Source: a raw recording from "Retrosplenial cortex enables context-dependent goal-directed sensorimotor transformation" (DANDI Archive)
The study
The authors ask how context changes the flow of cortical activity from sensation to movement. Thirsty head-fixed mice lick for water after a whisker deflection, rewarded under only one of two background noises; licking after a tone is always rewarded.

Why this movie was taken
It is one of many recordings, a calcium-insensitive control (tdTomato, line inferred) with a blue laser, probably without ChR2. Brightness changes reflect blood, movement or stray light, not calcium. One panel: widefield dF/F of left dorsal cortex through the skull, single cells unresolved; black -2.3%, white +6.1%, no haemodynamic or motion correction. Anterior right, lateral up, midline along the bottom; top right corner is outside the brain. Stated pixel 27.8 µm (enlarged 2x). Frames are 0.1 s (5 averaged). Four 5 s trials are joined without pauses, so the picture jumps at 5, 10 and 15 s. Brown noise (whisker rewarded). 1.0 s whisker, lick ~1.8 s, water; 6.0 s tone, lick ~6.6 s, water; 11.0 s whisker, lick ~12.1 s, water; 16.0 s no stimulus, no lick. The laser is on for 1 s from each time: just off the left edge (first, fourth trials), x 27%, y 46% (second), x 16%, y 60% (third; from left, top).

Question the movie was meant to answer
Without a calcium signal, does brightness change around the stimulus, laser or licking, and where and when?

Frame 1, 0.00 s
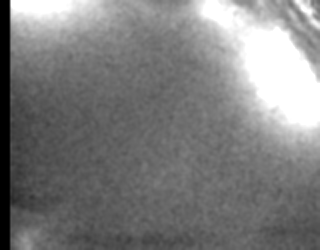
The left dorsal cortex of an awake, thirsty mouse is seen through the skull, from visual and retrosplenial areas posteriorly, through whisker somatosensory cortex, to frontal motor areas. In this task, whisker deflection normally excites barrel cortex within tens of milliseconds, activity then reaches whisker and tongue motor cortex, and the mouse licks for water. Here the neurons probably carry tdTomato, which does not sense calcium, so spiking should not directly change its fluorescence. What remains is the tissue itself: haemoglobin absorbs excitation and emitted light, so dilating vessels usually dim the signal over roughly a second, while brain movement or stray light can change it at once. The trials will test how much of each accompanies whisker, tone, laser and licking.

One second before the first whisker deflection and laser pulse, most of the cortex is uniform and near baseline, with no focal patch to suggest an evoked response. Yet the anterolateral margin already exceeds the top of the scale, as does a smaller posterolateral strip. Neither can be caused by the coming stimulus. The anterior patch follows the cortical border beside streaked non-brain tissue, so movement or stray light is my leading guess; a regional fall in blood volume is possible, but one frame cannot separate them.

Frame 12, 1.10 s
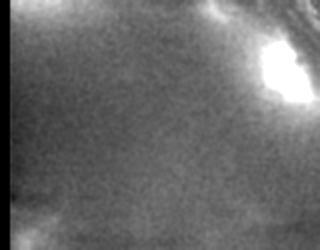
The brain is probably shifting slightly under the skull as the mouse breathes or moves, and this happens before any stimulus. The anterolateral bright margin collapses at 0.5 s, losing about three quarters of its saturated area within 0.1 s, regrows by 0.8 s and has shrunk again at 1.1 s. The collapse is too fast for arterioles to dilate. The posteromedial corner mostly does the opposite, darkest at 0.2 s, brightest at 0.5 s just as the margin collapses, and brighter again at 1.1 s, as expected if tissue tilts or slides beneath uneven illumination. This strengthens the movement explanation, though residual heartbeat-related blood pulsation could contribute. The broader dimming of posterior and lateral cortex, deepest around 0.6 s and partly reversed since, could include a blood-volume component.

At 1.1 s, just after the whisker deflection, barrel cortex shows no focal brightening, as expected of a calcium-insensitive fluorophore, and the posterior edge nearest the laser shows no glow. The latest margin change resembles the pre-stimulus one, so it cannot be credited to the whisker or laser.

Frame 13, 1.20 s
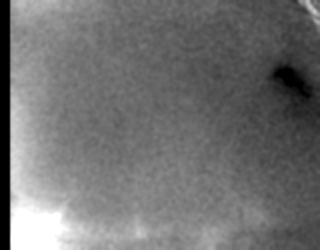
The brain has probably shifted abruptly beneath the skull, most likely because the mouse made a small body or facial movement. Within 0.1 s the anterolateral cortical margin drops from above the top of the scale to below the bottom, while the posteromedial corner saturates and the posterior edge brightens. This is the same opposing pattern as before the stimulus, but now the anterior margin reverses sign. The non-brain streaks beside it fade too, which also favours movement. Arterioles cannot reverse blood volume this fast.

The shift comes about 0.2 s after whisker onset and well before the lick. In other mice, whisker deflection can trigger quick whisking or facial movements, so a reflex is plausible, but a spontaneous movement would look the same. Laser light could add to the posterior brightening, yet that edge was dark at 1.1 s with the laser already on, and stray light would not darken the anterior margin. Barrel cortex still shows no focal response.

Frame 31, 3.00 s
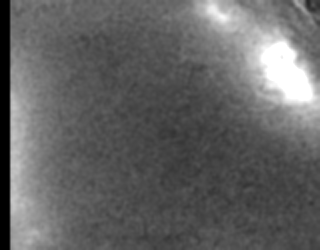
The mouse probably moves its face and body as it prepares to lick and then drinks, shifting the brain under the skull. By 1.5 s, before the first lick at about 1.8 s, anterior and lateral cortex fall below the scale while the midline and posteromedial cortex saturate. As the first lick comes, the posterior edge abruptly loses its glow, so the movement changes direction. The anterior darkening eases at 2.0 to 2.1 s, about 0.2 s after the lick, returns from 2.2 s and fades by 2.7 s; by 2.9 to 3.0 s the bright anterolateral margin is back. Repeated licking could drive these reversals, but tongue contacts are not visible.

Fine oblique streaks across frontal and medial cortex at 1.5 and 2.1 to 2.4 s are probably vessel edges displaced from their baseline positions, further supporting movement. Laser light is a poor explanation: the posteromedial corner stays saturated at 2.4 s, after the pulse ended. Central cortex dims by about 0.8% from 2.1 to 2.4 s and recovers most of this by 2.8 s, so displacement probably accounts for much of it and increased blood volume for less. Barrel cortex shows no focal brightening, but in a calcium recording this artefact could pass for frontal suppression and medial activation.

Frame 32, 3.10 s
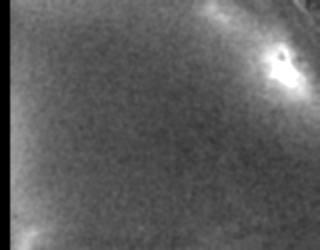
The brain appears to pause partway back to its pre-stimulus position, with a small residual shift under the skull, probably from breathing, pulse or the tail of the drinking movements. The anterolateral margin stays above the top of the scale but shrinks within 0.1 s, and the lateral strip beside it fades. The posteromedial corner barely changes and the posterior edge dims slightly, so this is not the earlier opposing pattern. Its size is no larger than the fluctuations before the whisker deflection, so it is not a new response to reward. The return is incomplete, because the margin is smaller and the posterior edge about 2% brighter than before the cue.

A small dark spot becomes clearer inside the anterolateral patch without obviously moving. It may be a vessel or a mark on the bone that saturation was hiding, so it need not be a local vascular event. Central cortex, including the barrel region, barely changes and sits only about 0.1 to 0.4% below its level just before the deflection. About 1.3 s after the first lick, there is therefore no deep, widespread dimming of the kind a large rise in blood volume would give, though a small one could go unnoticed.

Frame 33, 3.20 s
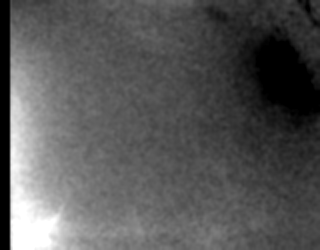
The brain has probably shifted abruptly under the skull again, so its settling at 3.1 s was only a pause. Within 0.1 s the anterolateral margin swings from above the top of the scale to below the bottom, while the posteromedial corner saturates and the posterior edge brightens. The non-brain streaks beside the frontal margin also turn dark, and this rules out a purely cortical cause.

The pattern closely repeats the one at 1.2 s, but now the laser has been off for over a second and no whisker stimulus is near. Neither is therefore needed to produce it, which weakens the reflex and laser readings of that earlier shift. Late drinking, swallowing or a postural movement could be responsible, but none is visible here.

The saturated corner ends at a sharp oblique edge, perhaps a large vein or a bone border displaced from its baseline position. Central cortex brightens slightly and diffusely, too fast for vessel dilation or constriction, and barrel cortex shows no separate focus.

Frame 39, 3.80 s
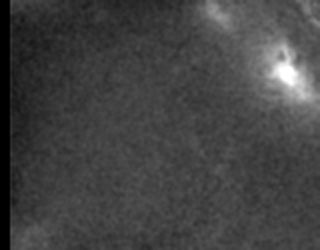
The brain appears to settle back in steps toward its earlier position under the skull, probably as the mouse relaxes after drinking or a postural movement. It holds the displaced state through 3.3 s, recovers much of the way by 3.4 s, pauses until 3.6 s, then shifts again. The anterolateral margin passes from below the scale to bright by 3.8 s, while the posterior edge loses its glow. Such stops and steps suit muscle-driven movement better than vessel tone.

The shift is probably not along one axis: the non-brain streaks brighten at 3.4 s, before the adjacent cortical margin, and posterolateral cortex darkens while the posteromedial corner fades. The small anterior spot stays dark and in place while its surroundings reverse sign, consistent with a fixed vessel or bone mark.

Central cortex, including the barrel region, dims diffusely to near baseline. Blood volume could contribute, but this mostly undoes the brightening at 3.2 s, so no separate vascular response is evident.

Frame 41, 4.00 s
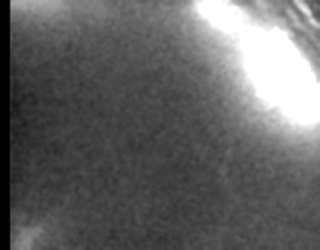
The brain has probably kept moving back under the skull toward the position it held before the whisker deflection: the bright anterolateral patch enlarges by 3.9 s, then by 4.0 s spreads far along the frontal margin and joins the lateral strip, reaching about the size it had at the start of the trial. The non-brain streaks beside it sharpen into bright and dark lines, as they were then, which fits tissue edges sliding back. Saturation now hides the small anterior spot, so its loss is not a vascular event.

This time the posteromedial corner does not darken but brightens slightly, as does the posterolateral corner, so a simple seesaw tilt is not enough. Movement along another axis is likely; arteriolar constriction is too slow. The return is not complete, since posterolateral cortex stays dimmer than at the start.

The laser is off, no stimulus is near, and central cortex, including the barrel region, stays close to baseline, about 0.7% below its level just before the cue. A modest rise in blood volume after licking could leave such a difference, as could residual displacement. In a calcium recording, this return from the drinking posture could be mistaken for frontal activation.

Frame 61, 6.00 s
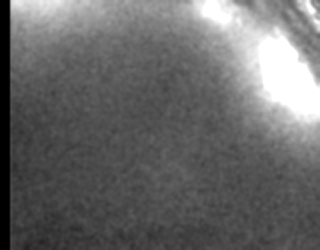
At the end of the first trial the brain probably stays near its resting position while the mouse remains restless. The bright anterolateral margin is broadest at 4.4 s and retreats by 4.7 s, while the posterior edge darkens further. Central cortex instead brightens by almost 1% from 4.2 to 4.9 s, as blood volume settling after licking could do, though displacement could too.

The second trial starts at 5.0 s, so its smaller margin and brighter posterior edge reflect a different moment in the mouse's behaviour, not recovery. Both trials begin with a bright anterolateral margin, so this is probably the usual resting state, bright only relative to the darker values reached around licking. The margin and centre change little until 5.8 s, suggesting a quiet posture.

At 5.9 s the mouse probably twitches: within 0.1 s the posterior edge and posteromedial corner fall below the scale, the midline darkens and central cortex dims by nearly 1%, too fast for arterioles. By 6.0 s, as tone and laser begin, these areas have partly recovered while the anterolateral margin is little changed. The brain therefore starts to shift about 0.1 s before the tone. No focal glow marks the laser target, and no auditory or barrel focus appears.

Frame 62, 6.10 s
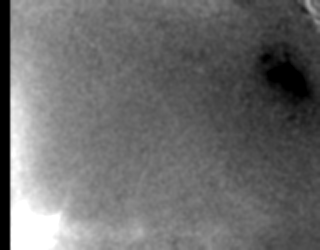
The brain probably jerks under the skull again, within about 0.1 s of tone onset and roughly 0.5 s before the lick. The anterolateral margin swings from above the scale to below it, the posterolateral strip loses much of its glow, and the posteromedial corner saturates as the posterior edge brightens. The non-brain streaks fade too, and vessel tone could not change this fast.

This repeats the shifts at 1.2 and 3.2 s, including the sharp oblique edge of the posteromedial corner, so the brain probably moves between similar positions. In other mice, sounds evoke whisker twitches and startle-like movements within 50 ms (PMC9905016), so the tone may have triggered this one. The brief posterior dimming at 5.9 s, before the tone, and the uncued shift at 3.2 s leave coincidence possible.

The laser now targets a different site, yet the pattern is the same and no focal glow appears there, which argues against stray light. Central cortex brightens slightly and diffusely, with no auditory or barrel focus.

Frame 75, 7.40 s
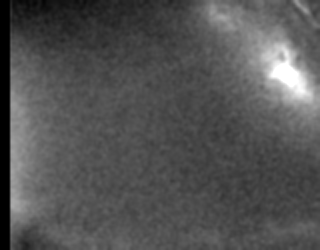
The mouse probably moves its face and body to lick and drink, shifting the brain under the skull much as in the whisker trial. By 6.3 s, before the lick at about 6.6 s, anterior and lateral cortex fall below the scale while the posteromedial corner stays saturated; the midline brightens and saturates around the lick. The anterior darkening eases at 6.8 to 6.9 s, returns by 7.1 s and flips to a bright margin by 7.4 s. In the first trial it also eased about 0.2 s after the lick and returned about 0.4 to 0.5 s after it, so the sequence seems tied to licking more than to cue type.

Fine streaks near the midline and frontally at 6.8 to 7.0 s, probably displaced vessel edges, support movement. The posterior edge falls below the scale at 6.7 s, just after the lick, while the midline stays bright, so more than one direction is involved.

The laser explains little: no glow marks its target, and the posteromedial corner is still saturated at 7.2 s, after it ended. Central cortex dims by about 1% between 6.9 and 7.2 s and is already recovering at 7.4 s, faster than arterioles usually act, so displacement probably dominates. Neither auditory nor barrel cortex shows a focus.

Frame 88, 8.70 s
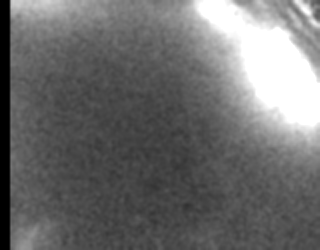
The brain first jerks back and forth under the skull, probably as the mouse keeps licking or swallowing, then returns toward its resting position. The anterolateral margin falls from bright to partly dark at 7.6 s and darker at 7.7 s, while the posteromedial corner nearly saturates, then is bright at 7.8 s, nearly neutral at 7.9 to 8.0 s and slightly dark at 8.1 s. Mice typically lick several times a second, so 0.1 s frames cannot resolve single tongue cycles. From 8.2 s the margin recovers in steps, saturating along the frontal border by 8.7 s as the non-brain streaks sharpen and the posterolateral corner brightens.

This resembles the recovery at 4.0 s, and here too the margin regains or exceeds its size before the cue, so the return probably marks the end of drinking rather than a new movement. The laser is long off.

Central cortex dims by about 0.8% over the second after 7.7 s. This slower, diffuse change about 2 s after the lick is what a modest rise in blood volume could give, but the return to rest overlaps it, so displacement could contribute. Barrel cortex shows no focus.

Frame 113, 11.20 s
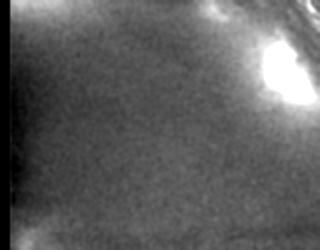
At the end of the second trial the brain probably stays near its resting position and keeps shifting slightly under the skull. The anterolateral margin shrinks by 9.1 s, then spreads wider from 9.3 s as central cortex brightens diffusely by about 1%, recovering the level it had before the tone. Blood volume falling after drinking could share in that recovery.

The third trial starts at 10.0 s from a different state, with a dark posteromedial corner and midline. Most of the cortex brightens by 10.3 s and dims by 10.7 s as the margin then shrinks, all before the whisker deflection. Movement is likely, with a possible blood-volume share.

At 11.2 s, about 0.2 s after whisker onset, the margin is smaller but still saturated. The abrupt reversal seen at this delay in the first trial has not occurred yet, so any reaction to the whisker is not fixed to that delay. The posterior edge is darker than before the cue, no glow marks the new laser target, and barrel cortex shows no focus.

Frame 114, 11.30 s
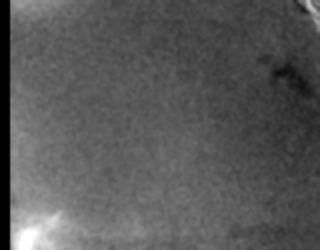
The brain probably jerks under the skull about 0.3 s after whisker onset and 0.8 s before the lick. Within 0.1 s the anterolateral margin falls from above the scale to an irregular dark remnant, the posterolateral strip fades and the posterior edge brightens. The posteromedial corner partly saturates behind its familiar oblique edge, and the nearby non-brain streaks weaken, as in the earlier jerks.

All three cues have now been followed by such a reversal, at 0.1 to 0.3 s. A quick facial or postural reaction to the cue is therefore more plausible, although the variable delay and the uncued shift at 3.2 s still allow coincidence. The trial without a stimulus will be a useful comparison.

The laser has been on since 11.0 s and its target shows no separate glow. Central cortex brightens only slightly and diffusely, without a barrel focus.

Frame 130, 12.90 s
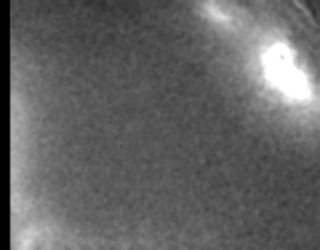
The mouse probably holds a pre-lick face or body posture, then licks and drinks, so the brain shifts under the skull in a similar sequence for a third time. The anterolateral margin falls below the scale by 11.5 s and the darkening spreads widely over anterior and lateral cortex by 11.7 s, about 0.4 s before the lick, lasting until 12.1 s. It eases by 12.2 s, when the lick is only about 0.1 s old, gives way to a brief bright margin at 12.3 s, returns from 12.4 to 12.6 s and becomes a bright margin again by 12.8 to 12.9 s. These steps follow the lick at delays close to those in the earlier trials, although the lick now comes later after its cue, so they are probably tied to licking and drinking.

Before the lick the midline and posteromedial corner already fade, lowest at 12.1 s, while anterior cortex stays dark, so more than one direction of movement is involved. The laser has just ended, but the posteromedial corner saturates and the midline brightens again by 12.4 s without it. Branching streaks then suggest displaced vessels.

Central cortex brightens by about 1% as the anterior darkening eases, then loses it by 12.7 s. Changes this quick suggest displacement more than blood volume; barrel cortex shows no focus.

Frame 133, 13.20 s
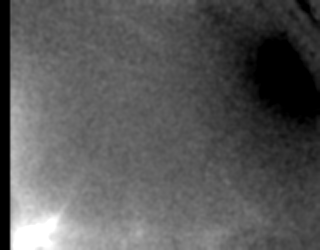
The brain probably swings back under the skull as the mouse keeps licking or swallows, about 1 s after its first lick. It first moves slightly further the other way: by 13.0 s the anterolateral margin widens while the posteromedial corner and posterior edge fade. The corner then saturates at 13.1 s while the margin is still weakly bright, and by 13.2 s the margin has fallen below the scale. Sampling at 0.1 s could split a single jerk this way, but arterioles could not reverse it so fast.

Similar reversals came about 1.4 and 1.0 s after the earlier first licks, so the shift at 3.2 s, which I called uncued, was probably part of drinking and is weak evidence that the cue-related jerks were coincidental. The laser has been off for over a second, so it is not needed. Central cortex brightens slightly and diffusely, undoing part of its recent dimming, with no barrel focus.

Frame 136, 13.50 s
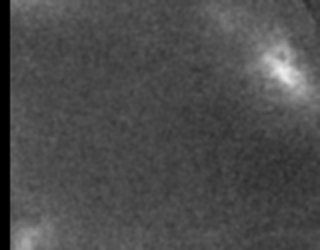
The brain probably rocks back and forth under the skull as the mouse keeps licking or swallowing, with the swings riding on a return from its displaced position. The anterolateral margin goes from below the scale to weakly bright at 13.3 s, partly dark at 13.4 s and brighter still at 13.5 s. The dark line in the non-brain tissue beside it fades, returns and weakens in step, which supports movement. Mice typically lick about 6 to 8 times a second, so frames 0.1 s apart would alias that rhythm; the alternation fits licking but cannot give its rate. The jerk at 13.2 s is better read as one swing of this series.

The posterior edge instead loses its glow steadily, and the posteromedial corner is faint by 13.5 s, so these regions mostly follow the slower return. Central cortex, including the barrel region, dims diffusely until 13.4 s and then levels off. Displacement probably explains most of this, with a small blood-volume share possible. The laser is off and no barrel focus appears.

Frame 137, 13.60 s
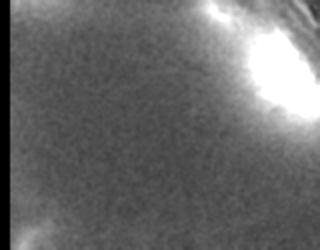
The brain probably slides back toward its resting position under the skull as the mouse keeps drinking or relaxes, about 1.5 s after its first lick. Within 0.1 s the anterolateral margin goes from partly bright to broadly saturated, about the size it had just before this trial's whisker deflection; a second bright patch appears further back along the lateral border, and the non-brain streaks sharpen. Vessels could not constrict this fast. The posteromedial corner barely changes, so this resembles the recovery at 4.0 s more than the seesaw jerks. Posterolateral cortex stays dimmer than before the cue, so the return is incomplete.

The similar recoveries in the first two trials came slightly later after the lick, so an exact delay is unlikely. One frame cannot tell another lick-related swing from a lasting return.

Frontal and medial cortex, among the dimmest areas at 13.5 s, brighten diffusely toward baseline. Reversal this quick suggests that displacement caused much of that dimming, leaving less for blood volume. The laser is off, and barrel cortex shows no focus.

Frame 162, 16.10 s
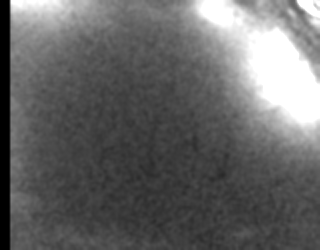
The change at 13.6 s now looks like a lasting return of the brain to its resting position, because the anterolateral margin stays saturated to the end of the third trial, as it was before the cue. On top of this the margin rhythmically widens and narrows about three times a second, with widest moments near 13.7, 14.0, 14.3, 14.5 and 14.8 s, while the posteromedial corner dims on several of them. This fits breathing, which runs near 3.6 Hz in immobile mice (PMC5368652), though frames at 10 Hz could also alias the heartbeat. Central cortex brightens slowly and diffusely until about 14.5 s, as it did late in the second trial, and falling blood volume could contribute.

The fourth trial starts at 15.0 s in a different state. After a one-frame brightening at 15.6 s, central and medial cortex dim gradually to 16.1 s while the margin stays broad. This pace suits spontaneous vessel dilation, and small dark streaks in frontomedial cortex by 16.1 s may be vessels; slow displacement could mimic both.

At 16.1 s, with the laser just on and no cue, no jerk has occurred, though cued ones took up to 0.3 s. The posterior edge nearest the laser does not brighten beyond its pre-laser level, so stray light is not evident.

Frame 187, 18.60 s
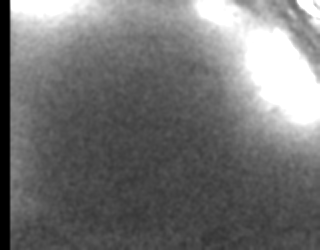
Without a cue or lick, the brain probably stays in its resting position, moving only slightly under the skull. The anterolateral margin remains saturated in every frame, whereas in all three cued trials it fell below the scale within about 0.5 s and stayed there for several frames before the lick. This ties the large reversals in these trials to cue reactions and licking.

Central and medial cortex keep dimming to a low near 16.7 to 17.1 s, then recover gradually by 17.7 s. This fall and rise of somewhat under 1%, lasting about 2 s without licking or an edge reversal, is the clearest candidate here for a spontaneous blood-volume change, though slow displacement remains possible. A one-frame brightening at 17.8 s is too quick for that and is probably a small movement; a shallower dip at 18.2 s recovers by 18.6 s.

The posteromedial corner also dips about every 0.4 to 0.5 s, most deeply at 18.2 s, within the oblique edge that bounded its earlier brightening. This faster rhythm suits breathing or breathing-linked venous filling better than arteriolar tone. The posterior edge shows no clear drop after the laser ends and is brighter at 18.6 s without it.

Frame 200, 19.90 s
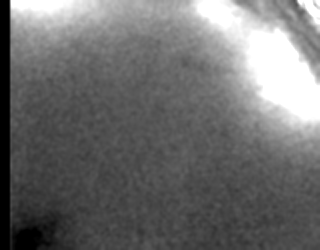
Without a cue or lick, the brain probably stays near its resting position and only rocks slightly to the end of the trial. The anterolateral margin remains saturated in every frame, with no reversal like those around cues and licking. The posteromedial corner darkens at 18.8 s, largely recovers by 19.0 to 19.2 s, then darkens again at 19.4 to 19.5 and 19.9 s. These dips are spaced slightly wider than those before them, so slow breathing or small postural movements are likely; an aliased heartbeat is possible because mouse pulse is close to the frame rate.

By 19.9 s the posterior edge also loses its faint glow within 0.1 s, nearly 3 s after the laser ended, so the laser cannot explain it. Central and frontal cortex change little, without a barrel focus.

In these four trials, then, the largest non-calcium signals lie at the cortical borders and accompany cues and licking. Slower central changes of about 1% are smaller, occur with and without licking, and may include blood volume, which cannot be separated from displacement here.

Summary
In this control, the fluorophore (probably tdTomato) does not sense calcium, so brightness depends on how the brain sits under the skull and how much light blood absorbs. At rest the anterolateral margin is bright relative to the darker values reached around licking (0.0, 5.0, 10.0 and 15.0 s). Within 0.1 to 0.3 s of each cue, the margin fell below the scale while the posteromedial corner brightened (1.2, 6.1, 11.3 s), probably as the mouse moved its face or body; before the tone, a brief posterior dimming came first (5.9 s). This state deepened before licking, eased about 0.1 to 0.2 s after the first lick, returned by about 0.5 s and reversed again during probable drinking (3.2, 7.6, 13.2 s). The margin then returned to about its pre-cue state (by 4.0, 8.7 and 13.6 s). Without cue or lick, it stayed bright in every frame (15.0 to 19.9 s). Changes within 0.1 s are too fast for arterioles; slower central changes of about 1% could include blood volume.

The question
Partly answered. Brightness does change without a calcium signal, most at the anterolateral margin, midline, and posterior and posteromedial borders. It reverses soon after whisker or tone (1.2, 6.1, 11.3 s), before the lick, and continues through licking (1.5 to 2.4, 6.3 to 7.4, 11.5 to 13.5 s). Smaller changes occur without either (0.0 to 0.9, 5.9, 15.0 to 19.9 s). No laser effect is evident: no glow marked the targets, whereas a jRGECO1a recording shows clear spots there; similar patterns recurred with the laser off (3.2, 13.2 s), and the fourth trial showed no clear onset or offset change. Barrel cortex showed no focus, as reported for tdTomato mice elsewhere (PMC8285666). In two other recordings of this mouse, the small anterolateral patch also darkens, for 0.1 to 1 s, with no listed cue or lick, so that sign alone is not specific; the wide darkening of anterior and lateral cortex there accompanied only the licked whisker trial. Four trials, with only one lacking both cue and lick, cannot separate cue from lick preparation, or movement from blood.

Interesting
1. Both cue types were followed by a similar brain shift 0.5 to 0.8 s before the lick, and a second control mouse shows an anterolateral fall after its cues. It could be a startle, whisking or lick preparation; trained mice do move tongue and jaw before licking (PMC8285666). I am moderately confident it is movement. Face video, cued trials without licks and frame registration would test this.

2. The shift sequence kept similar delays from the first lick although lick latency varied. Licking or swallowing probably drives it; confidence is moderate, with three trials. Aligning many trials to each tongue contact, using the unaveraged frames, would show whether brightness follows the lick rhythm.

3. The posteromedial corner repeatedly brightened behind the same sharp oblique edge (3.2, 13.2 s) and, without licking, dipped there about twice a second (16.2 to 19.9 s). This may be a large venous sinus sliding or changing volume with breathing; after drinking, the anterolateral margin pulsed at about three per second (13.7 to 14.8 s). Confidence is low to moderate. A vessel map, haemoglobin-sensitive reflectance imaging and recordings of breathing and heartbeat could separate these.

